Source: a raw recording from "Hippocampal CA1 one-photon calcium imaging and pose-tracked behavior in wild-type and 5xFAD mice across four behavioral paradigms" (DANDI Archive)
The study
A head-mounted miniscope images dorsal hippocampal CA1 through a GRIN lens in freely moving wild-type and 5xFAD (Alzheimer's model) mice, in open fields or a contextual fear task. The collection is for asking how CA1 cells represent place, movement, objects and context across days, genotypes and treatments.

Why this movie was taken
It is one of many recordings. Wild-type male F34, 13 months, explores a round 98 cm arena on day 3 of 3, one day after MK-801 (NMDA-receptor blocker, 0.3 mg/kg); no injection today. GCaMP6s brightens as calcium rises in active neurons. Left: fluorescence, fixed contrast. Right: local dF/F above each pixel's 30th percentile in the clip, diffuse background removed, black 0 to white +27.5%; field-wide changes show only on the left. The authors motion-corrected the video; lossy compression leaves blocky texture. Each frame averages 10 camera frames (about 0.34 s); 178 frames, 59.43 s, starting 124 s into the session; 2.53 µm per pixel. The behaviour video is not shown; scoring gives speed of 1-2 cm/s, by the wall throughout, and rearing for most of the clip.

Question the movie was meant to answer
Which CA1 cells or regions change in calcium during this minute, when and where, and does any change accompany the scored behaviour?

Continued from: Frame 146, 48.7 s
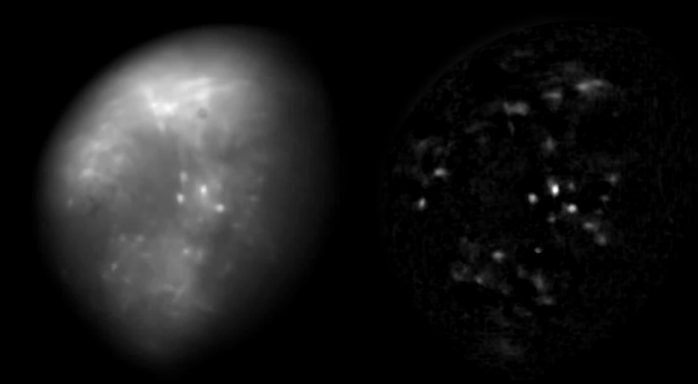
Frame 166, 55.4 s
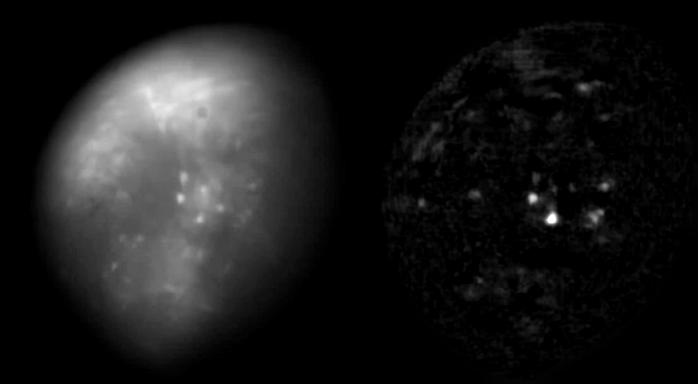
CA1 concentrates its strongest firing in a small cell between the central companion and the lower cell, while its neighbours take brief turns. This soma, in the same place as the small source active at 44 s and weak at 48.7 s, is near display maximum by 49.4-49.7 s, loses roughly a quarter of its signal by 52.0 s, rises partly to 53.7 s and jumps again at 55.1 s to its brightest level, also in raw fluorescence. These repeated rises, rather than the long bright period alone, show that it fires in several bursts; transients in this clip take some 2-6 s to halve.

Meanwhile the 4.7 s recruit and the lower cell of the right-hand pair run down. The central cell rises at 51.0-51.4 s, its companion at 51.7-52.0 s; both then fade, and by 55.4 s only the companion has clearly recovered. They may therefore share some input, but they need not fire together, which again favours two neurons. A cell right of the recruit is briefly active near 53.1 s, and a right-hand cluster joins by 54.4 s, perhaps several overlapping cells.

Lower patches quieten, probably neuropil or out-of-focus cells. Upper-left streaks strengthen with the field-edge rim, so motion could explain them.

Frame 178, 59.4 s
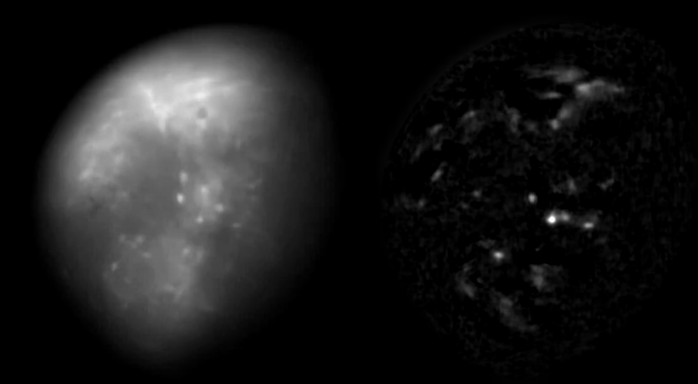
CA1's repeatedly firing small cell begins to run down as a few other cells take brief turns around it. That soma stays near display maximum until about 58.1 s, but this is clipping: its raw fluorescence declines from about 56.7 s, so its spiking has probably slowed since then. The central companion fired as the small cell jumped, around 55.1-55.7 s, and fades from about 56.4 s. In raw fluorescence both have lost about a third of their signal by the end, so their last bursts run closely in parallel, perhaps through shared input or by chance.

A softer source joins the small cell's right side at 56.7 s, is strongest near 57.4 s, then eases only slowly while the soma dims. That favours a neighbouring cell or neurite over scattered light. The lower cell and the 4.7 s recruit flicker weakly around 57-58 s. As the right-hand cluster fades, a compact source just below it emerges by 58.8 s, and the cell left of the lower cell, active at 17.8 s, fires again at 58.8-59.1 s; both are faintly visible in raw fluorescence.

Broad upper bands build from 57.4 s, reaching the upper left burster's position at 58.1-58.4 s, perhaps from that cell and neuropil, but a focus shift is also plausible. The minute thus ends in cell-by-cell turnover while rearing is scored without a break.

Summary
CA1 pyramidal cells receive CA3 and entorhinal excitation, and local inhibition keeps most of them quiet. Spikes admit calcium, which GCaMP6s reports as a fast rise and slower decay, here mostly 2-6 s to halve. Over this minute, a small active set kept changing membership. Central and upper cells led at first; a new central recruit fired at about 4.7 s, an upper right cell peaked near 10.1 s, and a lower cell led from 14.8 to 16.8 s. The upper right cell, a left-hand cell and the central cell started together at 17.8 s, and the network was quieter by 25.2 s. The lower and central cells fired at 26.5-27.2 s and again at 33.2-33.6 s, joined by left-hand and right-hand cells. The lower cell fired without the central one at 13.4, 21.8 and 40.0 s. The 4.7 s recruit returned at 46.7 s. A small cell between the central companion and lower cell then dominated from 49.4 s almost to the end. Recruitment alternated cell by cell, on a whole-field background that swung by up to 12%; its clearest rise, about 10%, ran from 24.5 to 27.2 s. The active area shrank from about 5% of the tissue early on to about 1% near 54 s.

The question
The movie answers which and when well: compact sources change at identifiable times, such as the upper right cell at 10.1 s, the lower and central cells at 26.5-27.2 s and 33.2-33.6 s, and the small cell from 49.4 s. Soft patches, left-edge streaks, upper bands and the whole-field swings are less certain, because neuropil, out-of-focus cells, blood flow or focus could produce them. It does not show that any change accompanies behaviour. Rearing is scored throughout except for short gaps (0.3-1.3, 18.9-19.2, 24.1-25.9, 27.8-29.3, 32.2-32.8 and 46.8-47.9 s). Whole-field brightness and active area differ little between rearing and gaps, within what shifted timings give by chance, although a consistent 2% brightness step should have been detected. Cell onsets are no commoner in the second after rearing starts than expected by chance. The joint lower-central onsets follow rearing starts at 25.9 and 32.8 s by about half a second, but the other starts show no such event. The mouse hardly moved, so locomotion cannot be tested; in two other wild-type clips with faster movement, whole-field brightness rises with speed (r about 0.7). The movie cannot isolate a residual MK-801 effect.

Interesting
First, the central cell's tapering lower process brightened and faded with its soma (27.2-32.6 s, 33.6-37.3 s), while its small companion fired at other times, such as 7.4, 14.4 and 20.1 s. I am fairly confident these are two cells. The process is probably a dendrite, perhaps of an interneuron or obliquely viewed pyramidal cell. Two-photon imaging and cell-type labelling could test this.

Second, the lower and central cells began together twice, but each also fired alone. With this few onsets, two coincidences arise by chance about one time in ten, so shared input is only a possibility. Whole-session traces compared with time-shifted controls would test it; silencing CA3 or entorhinal input could then identify a source.

Third, the small cell fired in repeated bursts from 49.4 s, decaying by about a quarter before rising again at 53.7 and 55.1 s, and its last burst ran in parallel with the companion's. This might reflect place coding while the mouse lingered or posture during rearing; that meaning is a guess. Unclipped traces aligned to position and rear onset, across repeated visits, could separate these.

